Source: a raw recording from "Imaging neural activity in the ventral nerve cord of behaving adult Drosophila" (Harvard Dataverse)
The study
The authors open the dorsal thorax of adult flies for two-photon calcium imaging of the nerve cord and neck connective during behaviour on a spherical treadmill.

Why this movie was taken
It is one whole trial of many, collected to assess the functional properties of DNa01, a pair of descending neurons; it was not picked for what it shows. The tethered adult female expresses GCaMP6s and tdTomato with split-Gal4 SS00731. Left: x-z cross-section of the neck connective, 0.208 µm/px horizontally, vertical (depth) scale unknown. Cyan is GCaMP6s (calcium), red is activity-independent tdTomato, white is both; cyan rising relative to red reports calcium, shared changes suggest tissue motion. Spots are not individually identified, may include other axons and are elongated by the optics; left/right is unrecorded. Frames are means of 2 scans, smoothed, fixed contrast, no motion correction added. Right: simultaneous infrared side view, one snapshot per frame, so steps and walking direction are unresolved; yellow is a computed tint on pixels that moved; black means no video (available 0.8-245.4 s). 300 frames, 0.821 s apart, 0-245.4 s. Air puff at 225.5 s; behaviour is otherwise spontaneous. No control group.

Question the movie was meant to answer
Does calcium in these axons change over the trial, and how does any change relate to the fly's movements?

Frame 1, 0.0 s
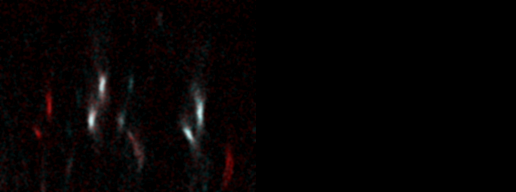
The neck connective carries descending axons from the brain to the ventral nerve cord, where leg and wing motor circuits lie, along with ascending axons returning to the brain. DNa01 is a bilateral pair of these descending neurons; in other work its firing predicts gentle steering during walking (PMC12279373). When such an axon fires, voltage-gated channels let calcium in, and GCaMP6s brightens, decaying over about a second or more, so bursts should register here but single spikes will not. tdTomato in the same axons ignores calcium, so it serves as the reference against tissue shifting as the fly moves. The trial asks whether calcium in these axons follows spontaneous behaviour, and later an air puff.

At the start, a left and a right group of axon profiles carry both GCaMP6s and tdTomato, the right slightly richer in GCaMP6s. Profiles within each group are paired with a similar oblique offset, as are the outer ones, so each pair is probably one axon, or one tight bundle, caught twice as the tissue shifted between the averaged scans. One bundle per side would suit DNa01, but this is a guess, since the driver line also labels some ascending neurons (PMC12279373). The outer axons show almost only tdTomato, so their calcium is low or they express little sensor. One frame cannot separate resting calcium from activity. With no video yet, the fly's behaviour is unknown.

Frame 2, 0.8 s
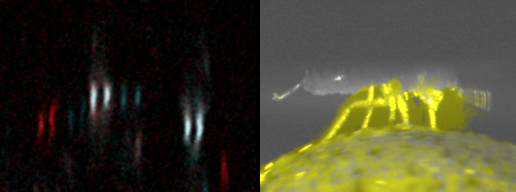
The fly is moving its legs on the treadmill, and the ball's surface has moved as well, so it is probably walking. One snapshot cannot show its steps or direction. The neck connective is being displaced at the same time: almost every axon profile now appears as two copies about 2.5 µm apart side to side, in tdTomato and GCaMP6s alike. Separate axons would not all split by one distance, so the two averaged scans probably caught the same axons before and after a tissue shift, perhaps driven by leg and thoracic muscle contraction.

The right-hand axon still carries slightly more GCaMP6s relative to tdTomato, much as before, and no axon shows a clear calcium rise. Activity that began before the recording cannot be excluded, because no quiet baseline has yet been seen.

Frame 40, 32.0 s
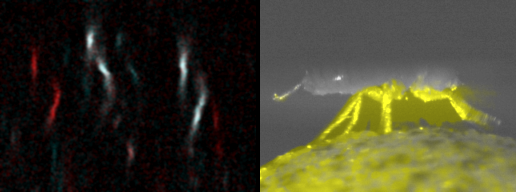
Calcium in the right axon dips and recovers around a brief pause, while calcium in the left axon stays high. Near 7 to 8 s the ball almost stops, and at first legs at one end, probably the forelegs, sweep in the air, perhaps grooming. The right axon's GCaMP6s falls by nearly half relative to tdTomato by 9 s, is still low in both separated copies at 9.8 s, and returns close to its earlier level by about 13 s, after the ball starts moving again at 9 s. The left axon, the small GCaMP6s-rich neighbour and the outer axons keep their ratios, which argues against displacement or a general loss of sensor signal. The right axon's firing therefore probably fell, and slow sensor kinetics would delay its recovery. One-sided loss of drive would suit a steering neuron, but turning is unseen.

For most of the rest of the interval legs and ball move, so the fly is probably walking, and both axons stay GCaMP6s-rich with only modest fluctuations. The connective keeps shifting, probably as leg and thoracic muscle contractions tug on the cord: profiles fork, merge and split again in both fluorophores, which strengthens the single-axon (or tight-bundle) reading. Without a longer rest, how far these levels lie above baseline is unknown.

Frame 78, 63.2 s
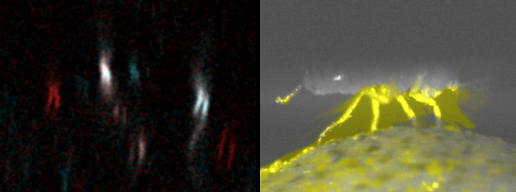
Calcium in the right axon dips again around a brief pause. At 36 to 37 s the ball is almost still; legs at one end, probably the forelegs, sweep in the air at 36 s and the others shift. The right axon's GCaMP6s falls by about a third relative to tdTomato by 37.7 s and recovers over the next 3 to 4 s of ball movement. The left axon falls much less. The small GCaMP6s-rich neighbour and the outer axons hold their ratios, and the right axon is a single profile at its lowest point, so overlapping copies do not explain the dip. Lower descending drive during a pause is the likeliest reading.

The left axon then settles at a slightly lower level from about 48 s while the right returns to its high level, both during continued movement. The left alone dips a little further near 59 s, when the ball briefly slows. So calcium on the two sides is not locked together, even when the fly keeps moving, probably walking.

The connective's displacement is loosely coupled to movement: axons are single profiles during the 36 to 37 s pause but also at times while the ball moves, and they split widely again around 48 to 53 s. The small neighbour persists and doubles with the others, so its ratio more likely reflects expression than a burst.

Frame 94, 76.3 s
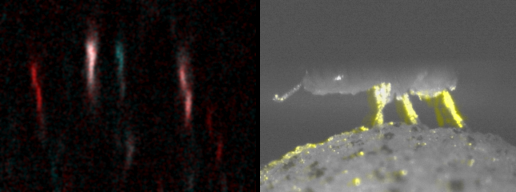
Calcium in both main axons falls as the fly pauses, recovers on the left first, and falls again at a second pause. After a short slowing of the ball at 65.6 s, the right axon dips modestly by 66.5 s and partly recovers. Then the ball stops at 70.6 to 71.4 s, and GCaMP6s drops relative to tdTomato on both sides: the left is lowest at 71.4 s, the right at 72 to 73 s in both separated copies. When the ball moves again from 72 s, the left is back near its earlier level by 73 s, while the right regains only part. The ball stops once more at about 75 s, and by 76.3 s both have fallen again, the right to its lowest level yet, although the legs still shift.

The small neighbouring profile keeps its GCaMP6s and the outer axons stay tdTomato-dominated, which argues against a general loss of sensor signal. The axons are single profiles in both still periods, so overlapping copies do not explain the falls. Less descending drive during pauses fits, with the sensor's decay spreading each fall over a second or two. In other work DNa01 hyperpolarizes when the fly briefly stops (PMC12279373). The slower right-hand recovery suggests that drive returns unequally.

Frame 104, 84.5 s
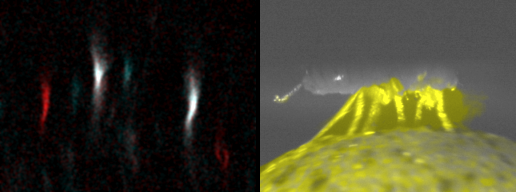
Calcium in both main axons rises again as the fly resumes vigorous movement, probably walking, after its near-pause. By 78 s the ball and legs are moving strongly and the left axon has regained GCaMP6s relative to tdTomato, while the right lags and recovers by about 79 s. The outer axons stay almost purely tdTomato and the small neighbouring profile stays GCaMP6s-rich, which argues against a general change in detection. The recovery strengthens the link between calcium and movement.

The two sides are not in step, however. The ball halts again briefly at 79.6 s, with legs at one end raised, and by 80.4 s the left axon has dipped, with both separated copies leaning toward tdTomato, while both right copies remain GCaMP6s-rich. At 82 to 83 s the right dips as the left recovers, with legs and ball moving. Unequal descending drive, as in steering, could do this, but turning is not resolved. Both are high at 84.5 s with strong ball movement. The right dip during continued leg movement, and tdTomato-rich lower tails at 80 s, keep uneven tissue displacement possible.

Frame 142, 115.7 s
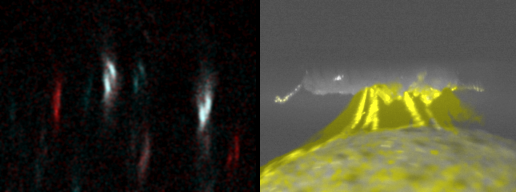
Calcium in the two main axons changes separately, first around brief stops and then during continued movement. At 87.8 s the ball halts for a moment and both axons dip only slightly. At 98.5 s the ball stops almost completely, and the left axon's GCaMP6s falls by about a third relative to tdTomato by 99.3 s, while the right stays high. The difference is visible in both separated copies on each side at 100 s, with the fly moving again, and the left climbs back only gradually, reaching its earlier level around 106 to 110 s. Sensor decay alone cannot explain such a one-sided fall, so drive to the left axon was probably interrupted and that to the right was not.

Near 108 s the right axon dips briefly while the left stays high, with the ball moving throughout. By 112 to 116 s both are GCaMP6s-rich. The small neighbouring profile and outer axons keep their ratios. This strengthens the earlier hint of unequal left and right activity, which would suit steering drive, but turning cannot be seen here.

The connective is still displaced repeatedly, and at 89 s the left axon's ratio differs between its upper and lower parts, so uneven tissue displacement may contribute to small differences.

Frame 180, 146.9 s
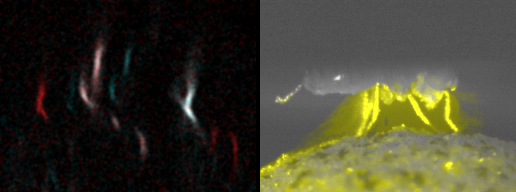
Calcium in both main axons falls twice as the fly stops twice, and recovers unequally each time. The ball is still from about 126 to 128 s, with legs at one end, probably the forelegs, sweeping at first and then standing. Both axons slide toward tdTomato through the stop, reaching about half of their previous ratio by 128 s. The connective settles, the axons become single profiles, and the small neighbouring profile stays GCaMP6s-rich. Movement resumes at 129 s; the left axon has largely recovered by 131 s, while the right recovers, dips again at 132 to 133 s and is GCaMP6s-rich by 136 s.

A second stop at 137 to 139 s, with the legs standing on a still ball, takes the left axon to its lowest level yet by 139.5 s and the right down to nearly half. After this stop the right leads: it is high by 143 to 144 s and the left reaches a similar level only at about 145 s. The left alone then dips again by 146.9 s, just after a brief slowing of the ball, while the legs move vigorously.

The falls during both stops support the link between rest and low calcium. The changing order of recovery suggests that the two sides receive different drive; steering could explain this, but turning remains unseen.

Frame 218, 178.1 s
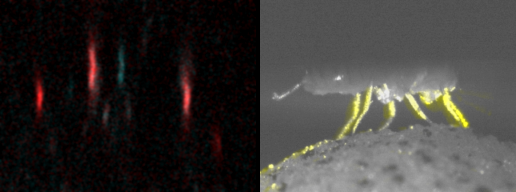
Calcium in both main axons falls during two stops, the second taking it to its lowest level yet. At 157.6 s, with the ball and legs moving strongly, both axons are rich in GCaMP6s. The ball stops at 161.7 to 164 s and both decline steadily, so the GCaMP6s still present in the left axon at 162.5 s is probably sensor decay rather than continued firing. When the fly moves again at 165 s, the right axon recovers within about a second while the left stays low until 168 s, in both of its separated copies; by 171.5 s both are high again. This one-sided lag suggests unequal descending drive.

From 172 s the ball is still, with legs at one end, probably the forelegs, sweeping at first, perhaps grooming. Both axons then fall together, smoothly and with a time constant of about 2 s, to roughly a third of their earlier ratio by 177 to 178 s. Such a smooth, matched decline suggests that firing largely ceased when the fly stopped, with the sweep doing nothing evident to sustain it. The axons have settled into single profiles, and the small neighbouring profile keeps its GCaMP6s, which argues against a general loss of sensor signal. The link between rest and low calcium is now strong.

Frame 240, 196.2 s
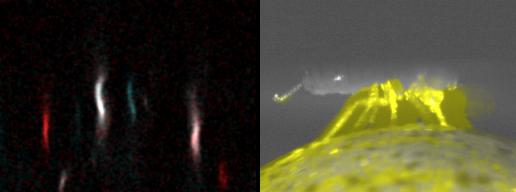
Calcium in both main axons rises as the fly leaves near-rest and resumes vigorous movement, probably walking, then falls when it stops and recovers as it moves again. The left axon gains GCaMP6s first: both its copies are paler by 181 s and rich by 184 s, while the right still leans toward tdTomato and catches up only by 187 s, about 3 s later. This lag would suit unequal descending drive, though turning is unseen.

From 191 to 194 s the legs stand almost motionless on a still ball, the clearest rest of this interval, and both axons shift back toward tdTomato. The right falls from a lower start and reaches its 178 s level by 194 s, while the left keeps about twice that level, perhaps because its sensor is still decaying from a higher value. Movement resumes at 194.5 s; the left rebounds within about a second, whereas the right stays low until 195 s and has recovered only partly by 196 s.

Both axons are single profiles at 178 and 196 s and through much of the rest, so overlapping copies cannot explain these changes. The outer axon stays tdTomato-dominated and the small neighbour GCaMP6s-rich. The link to movement is stronger, but whether calcium leads or follows it is unresolved.

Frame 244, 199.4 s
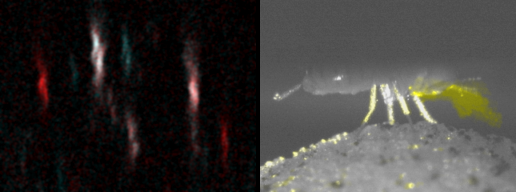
Calcium in the right axon rises briefly and then falls as the fly stops walking and turns to sweeping movements of the legs at one end, probably the forelegs. The right axon becomes GCaMP6s-rich by 197.8 s, while the legs still move vigorously and the ball is slowing. Both of its copies lean toward tdTomato by 198.6 s, and the axon leans further at 199.4 s. By then the ball is still and the remaining legs stand nearly motionless while the end legs sweep in the air, probably grooming.

The left axon stays GCaMP6s-rich through 198.6 s and then pales partly at 199.4 s. Its later fall from a higher level suggests that its drive ended later than the right's, though uneven displacement could contribute. Falling calcium on both sides during the sweep fits a closer link to walking than to leg movement in general, but one short bout cannot settle that.

The connective rises in the section as the fly stops, in both fluorophores and on both sides, so this shift is tissue displacement rather than activity.

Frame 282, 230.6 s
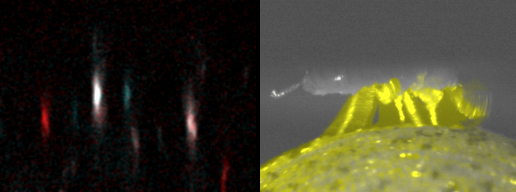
Calcium in both main axons falls to a sustained low as the fly rests, and after the air puff it rises on the left several seconds before the right. A short movement bout at 202 to 203 s briefly raises the right axon's GCaMP6s while the left keeps falling. From 204 s to the puff at 225.5 s the legs stand on a still ball and only a part under one end of the body shifts slightly. The left is tdTomato-dominated by 204 s and the right by about 210 s, at roughly a quarter of their level during vigorous movement. This is the quiet baseline the early frames lacked.

The fly moves at once after the puff, with both axons still low at 225.7 s. The left axon rises within about a second, holds through a brief halt at 228 s and is very rich by 230.6 s. The right stays near baseline until 229.8 s, with both its copies tdTomato-rich at 226.5 and 229.8 s, and is only moderately raised at 230.6 s. Sensor kinetics are common to both sides and cannot explain this lag, so descending drive probably returned on one side first. A single puff cannot separate sensory drive from walking.

The axons split repeatedly between 204 and 218 s despite still legs, so leg movement is not the only cause of displacement; gut, proboscis or other body movements may contribute.

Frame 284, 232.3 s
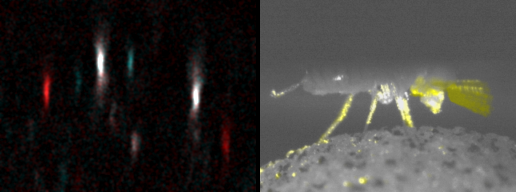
Calcium in the right axon rises late in the post-puff movement bout and is still high as the fly stops walking. At 230.6 s this axon still leans toward tdTomato. By 231.4 s, while legs and ball move vigorously, both of its separated copies have gained GCaMP6s, so overlap cannot explain the shift. The left axon, already rich, leans slightly further toward GCaMP6s. The right began to rise 3 to 4 s after the left, a lag similar to that near 181 to 187 s, which again suits unequal descending drive.

By 232.3 s the ball is almost still and most legs stand on it, while an appendage at one end, probably a foreleg, sweeps in the air. Both axons are single, bright profiles with plenty of GCaMP6s; the left has slipped slightly from its peak, and the right has reached the same level. High calcium just after the stop probably reflects slow sensor decay, though continued firing during the sweep is possible. The outer axons stay tdTomato-dominated.

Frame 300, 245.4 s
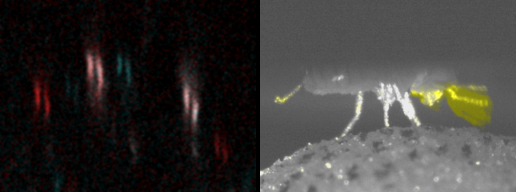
Calcium in both main axons falls as the fly stops, rises with its last vigorous bout and falls again when the bout ends. At 234.7 s both axons already lean toward tdTomato while the end legs still sweep above a still ball, so the high calcium at 232.3 s was probably sensor decay rather than drive for the sweep. From 236 to 240 s the fly stands. The left keeps falling toward its resting level, but the right levels off at about twice its pre-puff level and stays there, throughout its depth. Decay alone would have continued, so the right axon probably keeps some drive without walking. In other work DNa02, a related steering neuron, responds to lateralized odour even in immobile flies (PMC12279373).

Movement resumes at about 240 s. By 241 s legs and ball move vigorously, and both widely separated right copies are GCaMP6s-rich while the left recovers only partly. The right thus leads here, so its earlier lag was not a fixed order; unequal, perhaps steering-related, drive fits. By 245 s sweeping has resumed on a still ball and both axons are paler.

Over the trial, calcium follows bouts of probable walking, and sweeping on a still ball does not slow its decay. Whether it drives walking, and whether these profiles are DNa01, remains unresolved.

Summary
DNa01 descending neurons carry commands from the brain through the neck connective to leg circuits in the nerve cord. Firing admits calcium and brightens GCaMP6s, while tdTomato marks the same axons regardless of activity. Two main axons or tight bundles, one per side, changed their ratio here; whether they are DNa01 is unproven. Through the first minute the fly probably walked much of the time, and calcium stayed high apart from right-sided dips around brief pauses near 8 and 36 s. From 70 s, most longer stops were followed by falls on both sides (70-72, 75-76, 126-128, 137-139, 162-164, 172-178 and 191-194 s), and renewed movement by recovery, often on one side first. During the long rest from about 204 to 225 s both settled at roughly a quarter of their level during vigorous movement. After the puff (225.5 s) the fly moved at once; the left axon rose within about a second, the right only from 230 s. After stopping, calcium fell by 234.7 s, the right then levelling off above rest, rose near 241 s and was falling again at 245.4 s.

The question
Yes for the first part: calcium in the two main axons very probably changes. GCaMP6s rises and falls relative to tdTomato in single, unsplit profiles and in matching separated copies, while the outer axons and small GCaMP6s-rich neighbour keep their ratios. Its relation to movement is close. Each axon's ratio follows recent ball movement, smoothed over about 2.5 s as slow sensor decay would do (correlation about 0.9 on each side), and when the ball stops the ratio usually decays over 2 to 3 s. Axons in another fly's trial from the same dataset also covary with ball movement. The match is imperfect: one axon can stay high or low while the other changes, and the right held an intermediate level while the fly stood at 236-240 s. Ball and leg movement are too tightly linked here to separate by correlation. Steps and turning are unseen, so steering cannot be tested, and one uncontrolled trial with one puff cannot show whether calcium drives, follows or merely accompanies movement.

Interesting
First, the two sides change unequally, and neither always leads: the left rises first near 181 s and after the puff, by about 3 to 4 s, the right near 165, 202 and 241 s. In other work left-right differences in DNa01 firing go with turning (PMC12279373), so steering drive could explain this. Confidence is high that the sides differ, low for steering; ball-rotation tracking with motion-corrected ratios, then one-sided activation, would test it.

Second, calcium decays at about the same rate whether the fly stands still or sweeps its end legs, probably grooming, on a still ball (172-176, 199-200, 233-235 s). These axons may be recruited for walking rather than any leg movement. Confidence is moderate, since sweeps were few and short; scored grooming and walking bouts across flies would test it.

Third, the connective shifts even while the legs stand still (204-218 s). Gut, proboscis or abdominal movements could pull on it. Confidence is high for displacement, low for its cause; filming those parts alongside faster imaging would test it.

